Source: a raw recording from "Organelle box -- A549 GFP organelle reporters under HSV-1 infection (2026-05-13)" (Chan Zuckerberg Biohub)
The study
Live A549 human lung adenocarcinoma cells, with one GFP-tagged organelle marker per well, are filmed uninfected or after adding mCherry-tagged herpes simplex virus 1 at MOI 3. For this marker there are 9 uninfected fields (well A3) and 16 infected fields (well B3).

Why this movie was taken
It is one uninfected control field from well A3, for comparison with infected fields; it was not chosen for what it shows. Top left: GFP-LAMP1 (lysosome marker), maximum projection that may not span the cells' whole depth. Top right: label-free phase reconstructed from brightfield, one plane. Bottom left: viral mCherry channel, one plane; it would report infected cells. Bottom right: Hoechst (DNA), one plane. Spinning-disk confocal, 0.352 µm per pixel. Eight frames, 3 h apart, from 0 to 21 h, timed from virus addition to the infected wells. Cells can move, divide or detach unseen between frames. Fluorescence is reduced in size, with gamma 0.7 and fixed contrast; the brightest parts can saturate. Bleaching, drift and focus are not corrected. Fields of one well may overlap and are not independent replicates.

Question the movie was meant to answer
Without virus, do the LAMP1 signal, cell shape and number, and nuclei change over 21 h, and what does the mCherry channel show?

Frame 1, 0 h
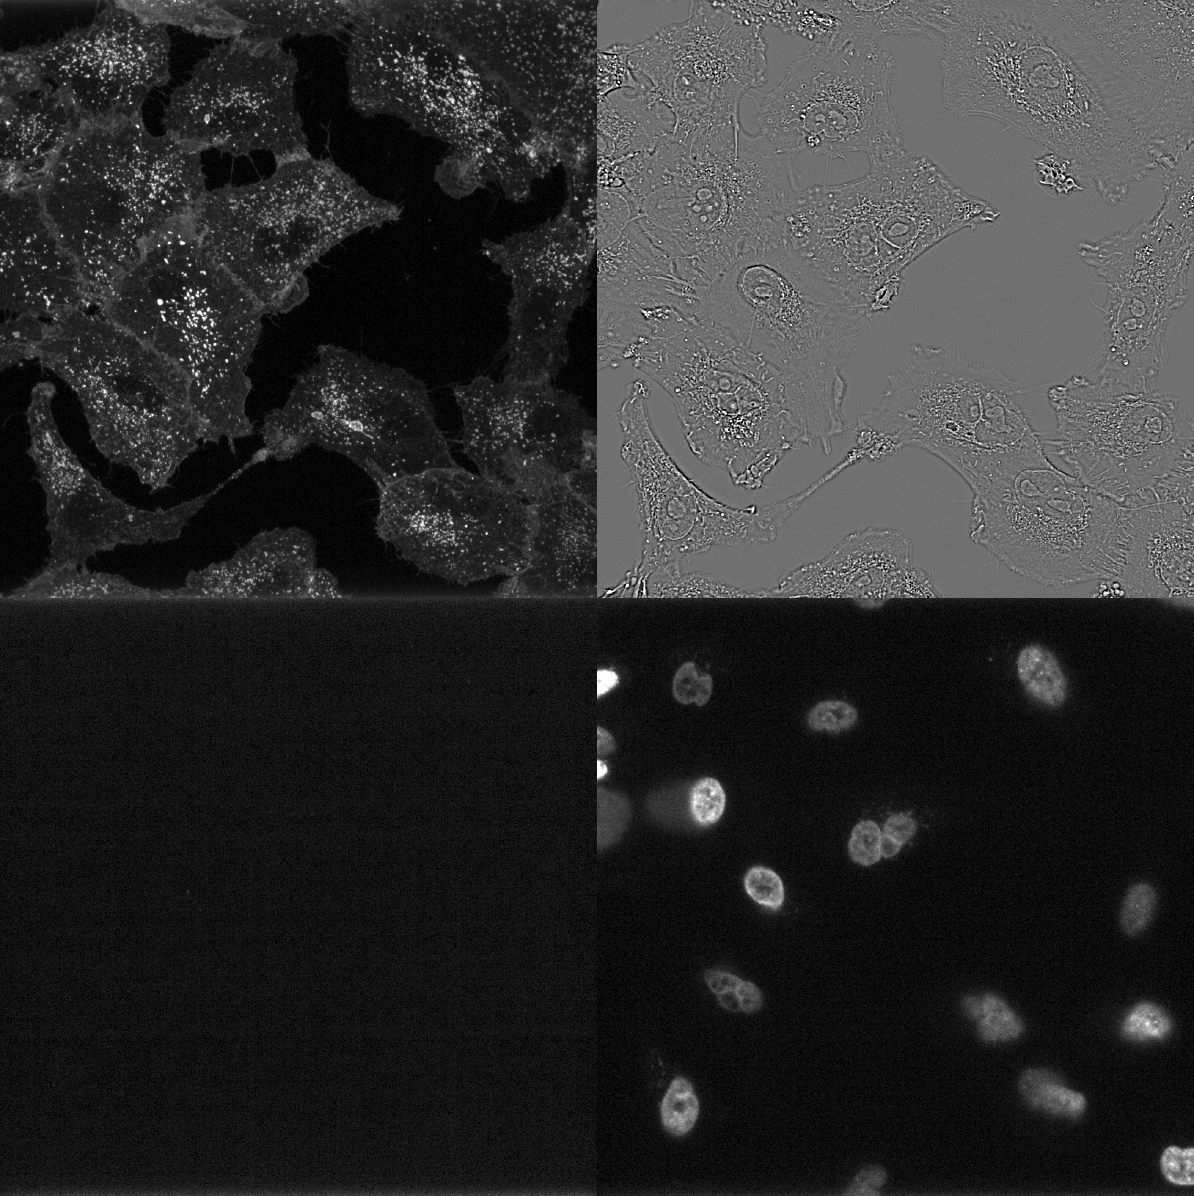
These A549 cells, an adherent epithelial line from a lung adenocarcinoma, are spread flat as a subconfluent sheet, in contact with neighbours in places and with free edges around open gaps. LAMP1 is a heavily glycosylated membrane protein that lines late endosomes and lysosomes, the acidic compartments that digest endocytosed and autophagic cargo. Motors carry these organelles along microtubules, inward by dynein and outward mainly by kinesins. GFP-LAMP1 here marks many separate puncta, densest near the nuclei but scattered outward, with two large ring-like compartments in one cell. Its fainter outline of cell borders and fine edge protrusions probably reflects tagged protein at the plasma membrane, through which newly made LAMP1 mostly passes on its way to lysosomes in other cells (PMC13193097). Puncta brightness differs between cells, perhaps through expression level or lysosome load.

Hoechst shows interphase-looking nuclei, with no clear mitotic figure. Several are notched or divided into lobes, so irregular nuclei already exist without virus and cannot by themselves signal infection; failed or faulty divisions are one possible origin. Two small, intensely stained nuclei in thick, granular cells are cut off by the edge of the view and cannot be staged, but compact bright nuclei are also part of the uninfected baseline. A long, thin process links two cells, either a migrating cell's tail or a leftover division bridge.

The mCherry channel holds only background, as expected without virus. This field will show how far lysosomes, nuclei and cell number drift from growth, movement and imaging alone.

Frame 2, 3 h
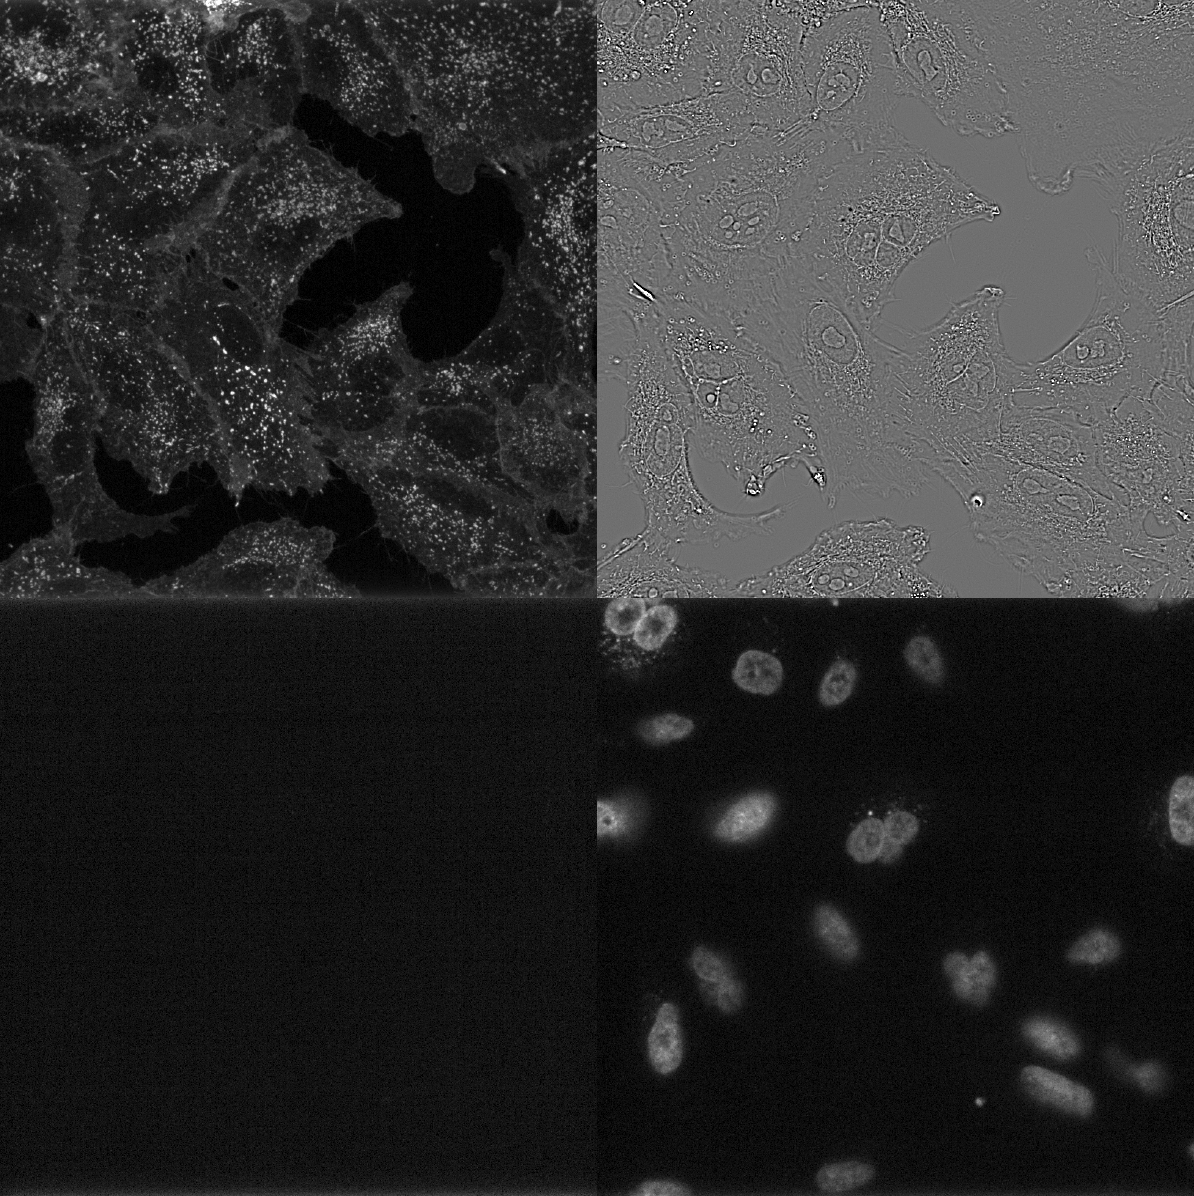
The sheet is rearranging as cells crawl and spread into free space: the central gap has narrowed by about two fifths, and one cell with a lobed nucleus has pushed into it behind a pointed extension. The thin link noted earlier is gone, leaving a shorter process on one cell. A migrating cell's tail letting go fits well, but a division bridge could also have broken.

Lysosomes moved with their cells. In a cell with large, very bright LAMP1 puncta beside the gap, the compact cluster has loosened into a wider spread beside the nucleus as the cell changed shape, probably because microtubule transport redistributes them. The large ring-like compartments are no longer obvious. At a corner of the view, a multinucleate cell has entered with a dense, bright lysosome cluster.

More nuclei lie in view. With no mitotic figure caught, entry such as this from outside the field may account for much of it. The brightest nuclei now look dimmer and softer, through flattening, bleaching or focus. Hoechst specks beside the multinucleate cell's nuclei, and fewer near others, may be dye or autofluorescent material in acidic organelles, or mitochondrial DNA. mCherry remains at background.

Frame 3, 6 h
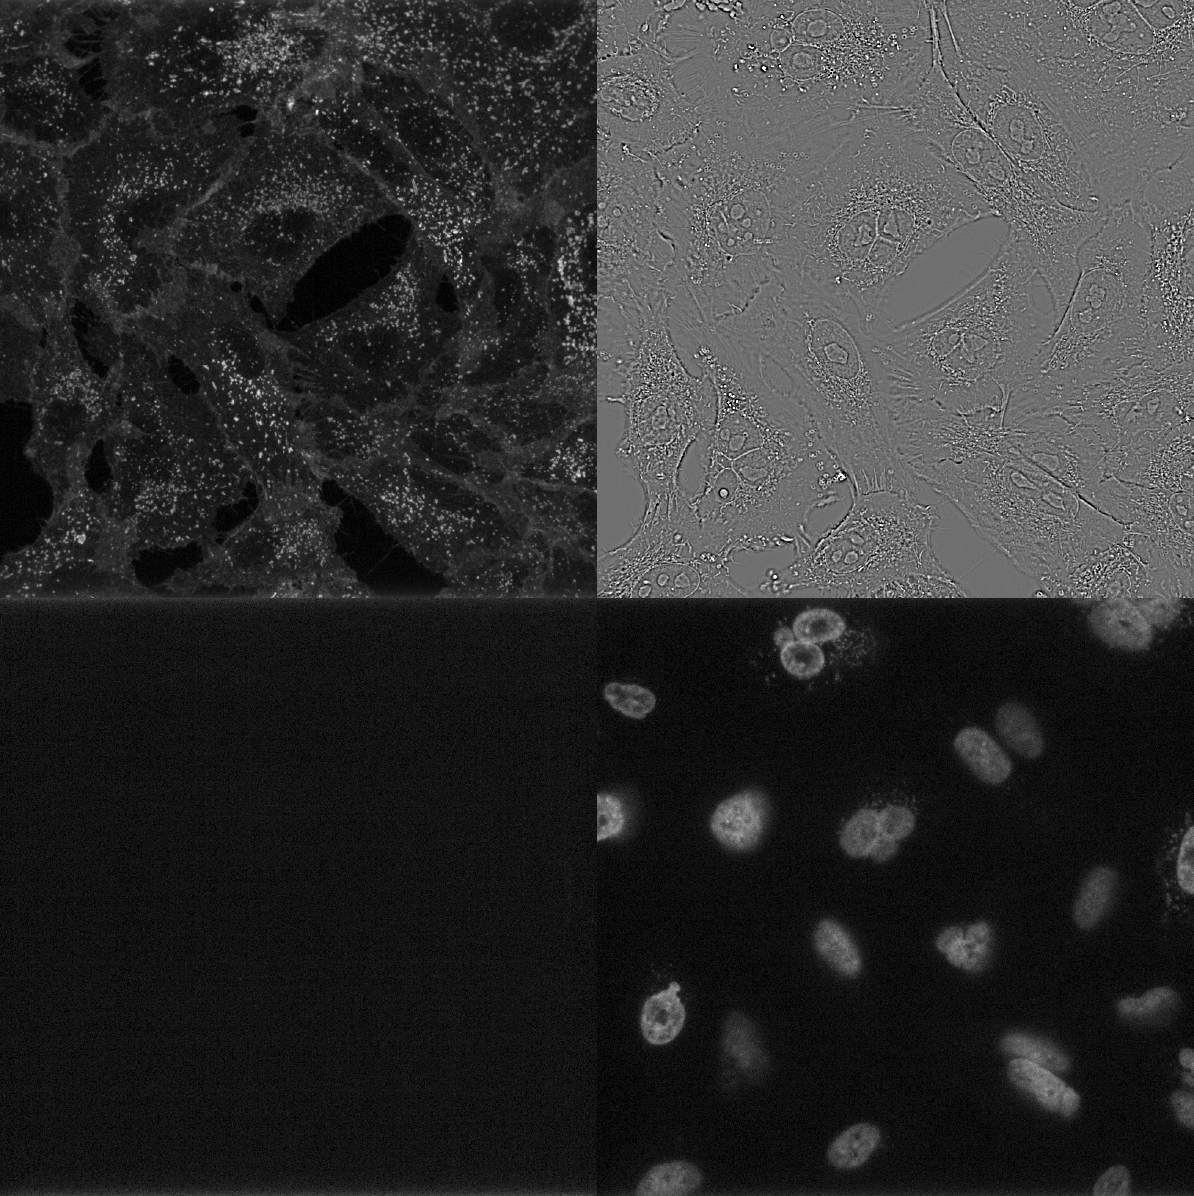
The cells keep spreading and joining up, so the sheet is approaching confluence by movement rather than by any division caught here. The two lobed-nucleus cells facing the central gap now meet neighbours at its ends, leaving an oval hole of about 850 µm², under a seventh of the gap at the start. Its smooth, taut edges suggest actomyosin tension between adhesions, though actin is not labelled. Fine strands of GFP-LAMP1-positive membrane span several smaller gaps, probably retraction fibres or protrusions.

Lysosomes remain separate puncta that follow cell shape, and they flank the nuclei in the elongated cells. The cell with large, bright puncta keeps its cluster beside the nucleus, but dimmer. Puncta have dimmed across the whole field since 0 h, so bleaching, general thinning or lower protein level is likelier than a change in that one cell.

The multinucleate cell from the field's corner has apparently crawled inward with its dense lysosome cluster and Hoechst specks, revealing a small third nucleus. Another nucleus, pear-shaped before, is now rounder with a narrow bud, so nuclei deform without virus too. Elsewhere a lobed nucleus is much dimmer in Hoechst yet intact in phase, favouring focus over DNA loss. mCherry stays at background.

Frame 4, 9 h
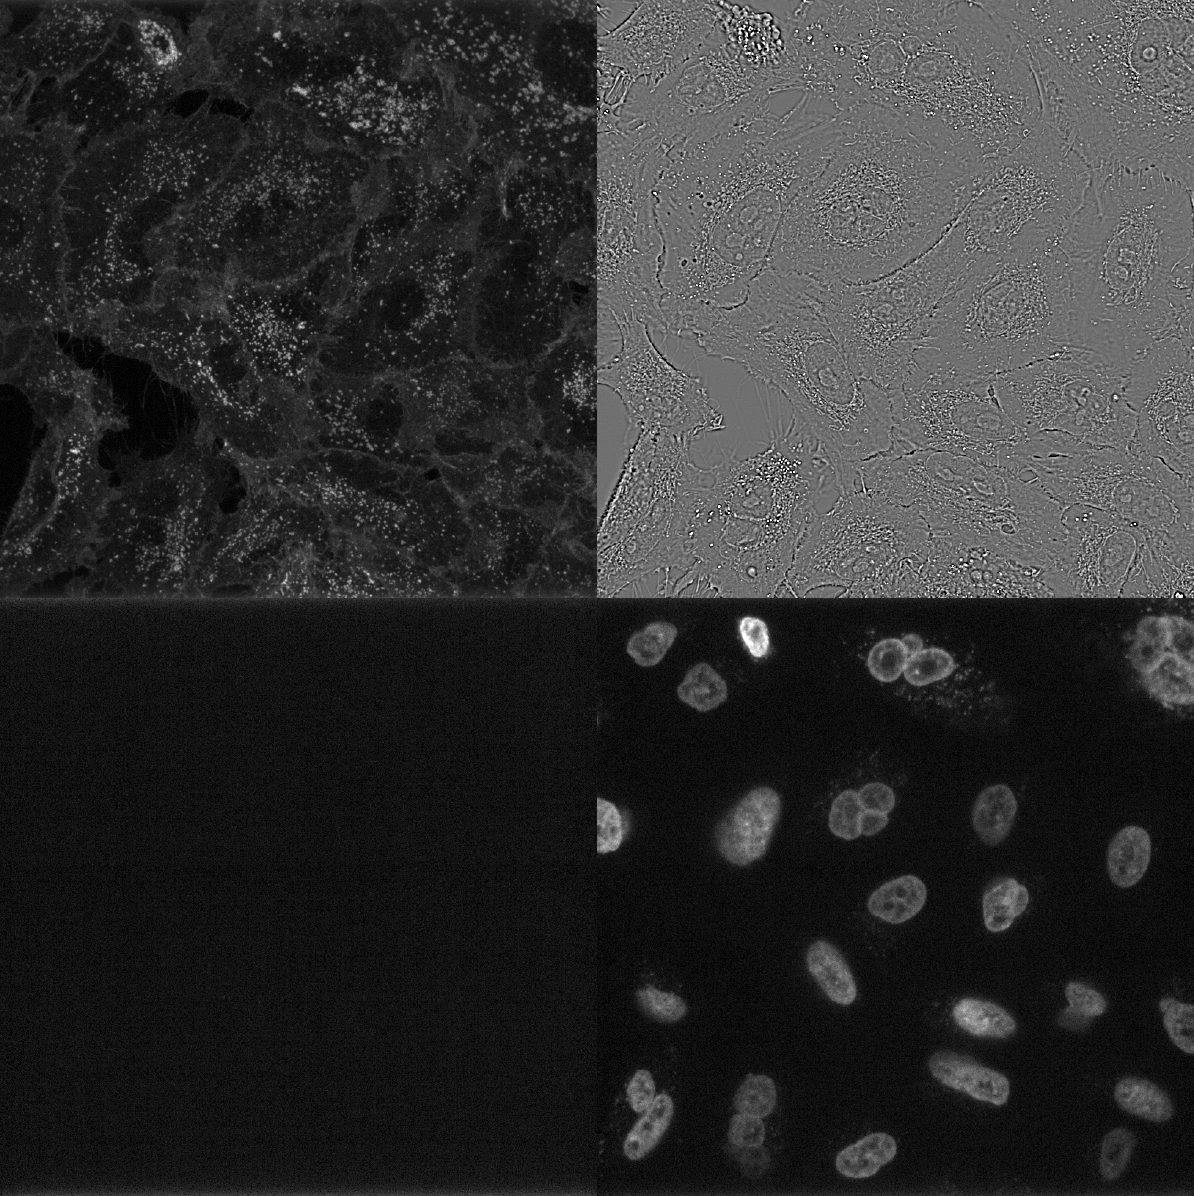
The sheet has sealed its central gap while opening another nearby. Cells now meet across the oval hole, and a nucleus lies close to where it was, probably from one of the paired cells beside it, so crawling closed the space without a division being caught. Toward the free edge, neighbours have pulled apart, and thin GFP-LAMP1-positive strands bridge into the new space of about 800–900 µm², as retraction fibres would.

A small, rounded, granular cell has appeared with a compact, very bright Hoechst nucleus and LAMP1 crowded in a ring around it. Condensed chromatin in a dying cell would look similar, but the nucleus is not fragmented. In an overlapping field of the same well, a crawling, elongated cell with an equally bright nucleus lay just outside this view at 6 h. A motile cell that has pulled itself together is therefore the likelier reading.

The migrating multinucleate cell keeps three nuclei, and its Hoechst specks spread with its lysosome cluster, which favours dye or autofluorescent material in acidic organelles. The dim lobed nucleus now shows clearer lobes, supporting focus over DNA loss. More nuclei are visible, partly through entry and focus. mCherry remains at background.

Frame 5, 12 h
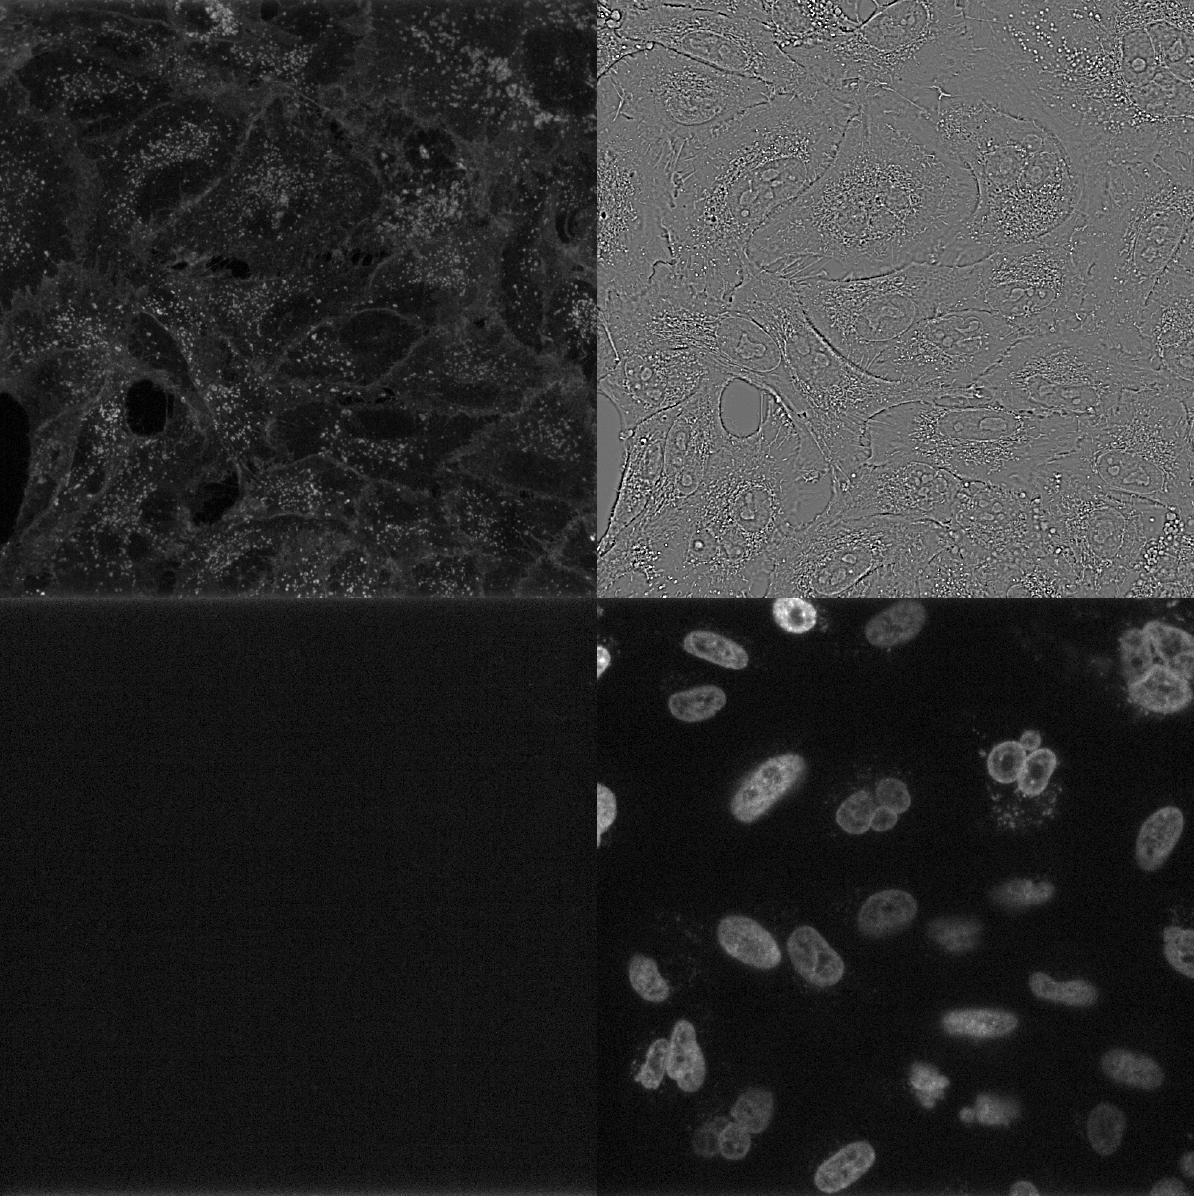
The sheet is becoming more confluent as cells crawl in. The newly opened gap has shrunk to a taut-edged oval of about 200 µm² and a smaller opening, both still crossed or fringed by GFP-LAMP1-positive strands. Along one border of the large central cell, slits bridged by similar strands suggest neighbours being pulled apart while some contacts hold.

The migrating multinucleate cell has moved about 50 µm deeper into the sheet in 3 h, keeping its three nuclei and carrying its lysosome cluster and Hoechst specks, which still lie together.

The compact bright nucleus has shifted toward the field's edge, a step the overlapping field also shows. It is now rounder, larger and textured around a dark nucleolus-like area. A dying nucleus would not be expected to decondense this way, so the cell had probably only rounded up.

Elsewhere in the sheet, two small, irregular nuclei, one with a detached-looking bud, lie near where a single long nucleus was. They could be daughters of an unseen division, but movement or entry is also possible. Two mid-sheet nuclei are blurred, probably by height or focus. mCherry remains at background.

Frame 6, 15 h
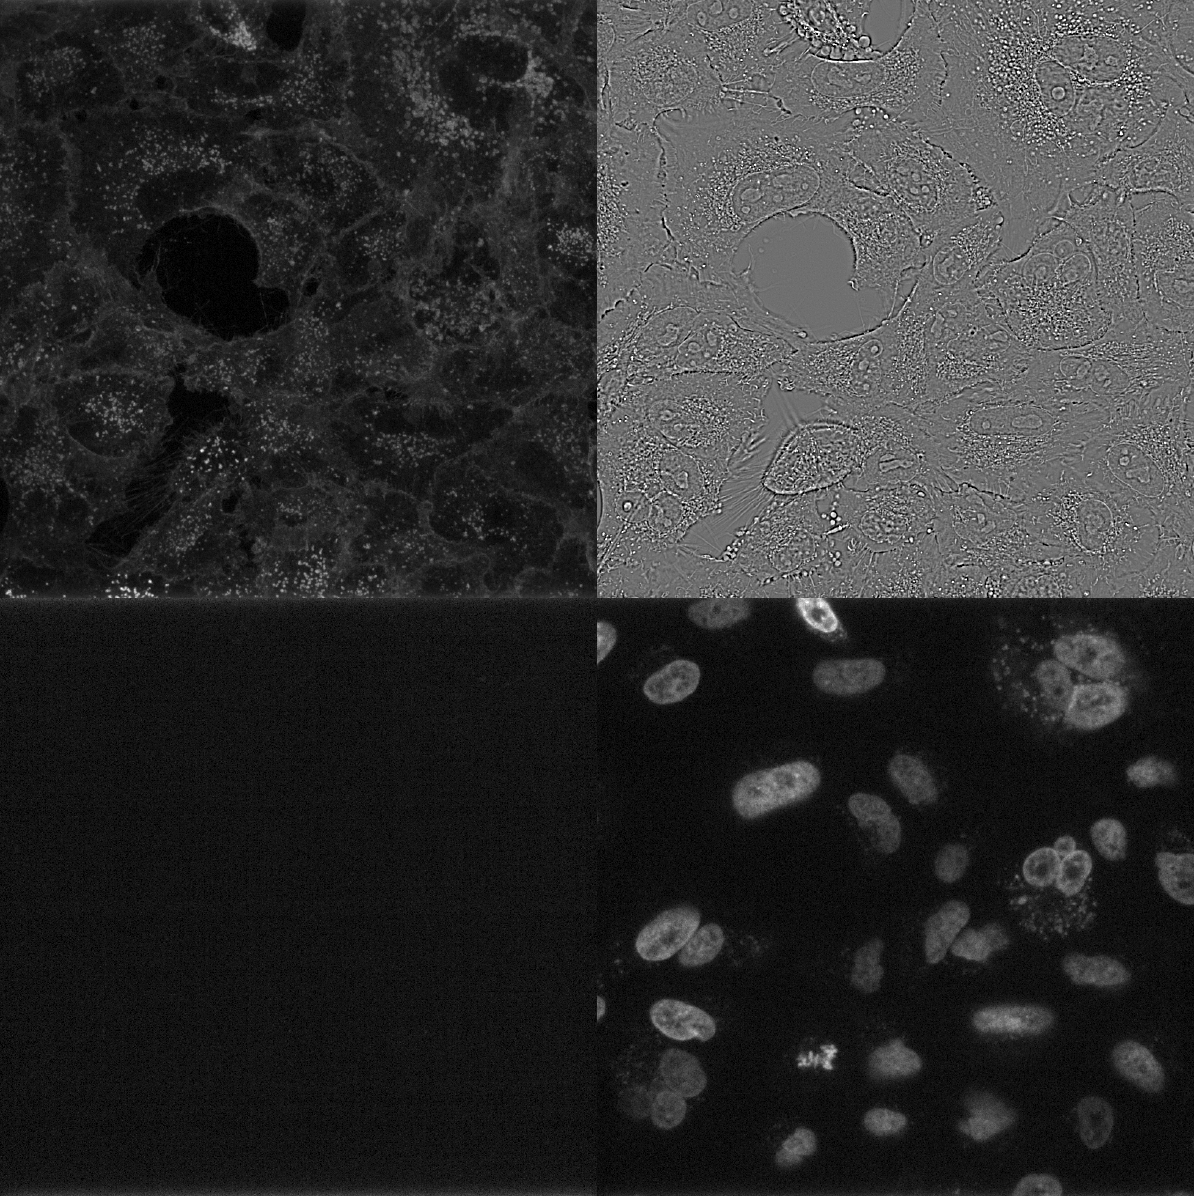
The sheet now shows this field's first clear mitosis. Beside a fibre-crossed gap a cell has rounded up, with a thick phase edge, and its Hoechst signal is condensed into an uneven band of chromosomes, some apparently off-axis. That fits prometaphase or early metaphase. Fine GFP-LAMP1-positive retraction fibres fan into the space beside it, as expected when a spread cell withdraws but stays anchored. Its lysosomes remain bright, separate puncta, and look denser probably because the cell is thicker.

The closing trend has reversed locally: a large, smooth-edged hole of about 1400 µm² occupies ground the big central cell covered. A similar lobed nucleus remains within several micrometres of its earlier place, now at the rim, so that cell has probably withdrawn its outer cytoplasm toward its nucleus rather than migrated away. The slits along its border were likely early contact failures. A neighbour now covers the site of the taut oval, but an irregular gap has opened just beside it, next to the mitotic cell.

The migrating multinucleate cell keeps its nuclei and lysosome cluster. A larger three-nucleus cell has moved further into view, its Hoechst specks again lying in the zone of its swollen, ring-like LAMP1 compartments. The compact-nucleus cell looks elongated, thick and vesicle-rich, so stress remains possible. mCherry shows no infection-like signal, only barely detectable specks over the larger multinucleate cell, probably autofluorescence.

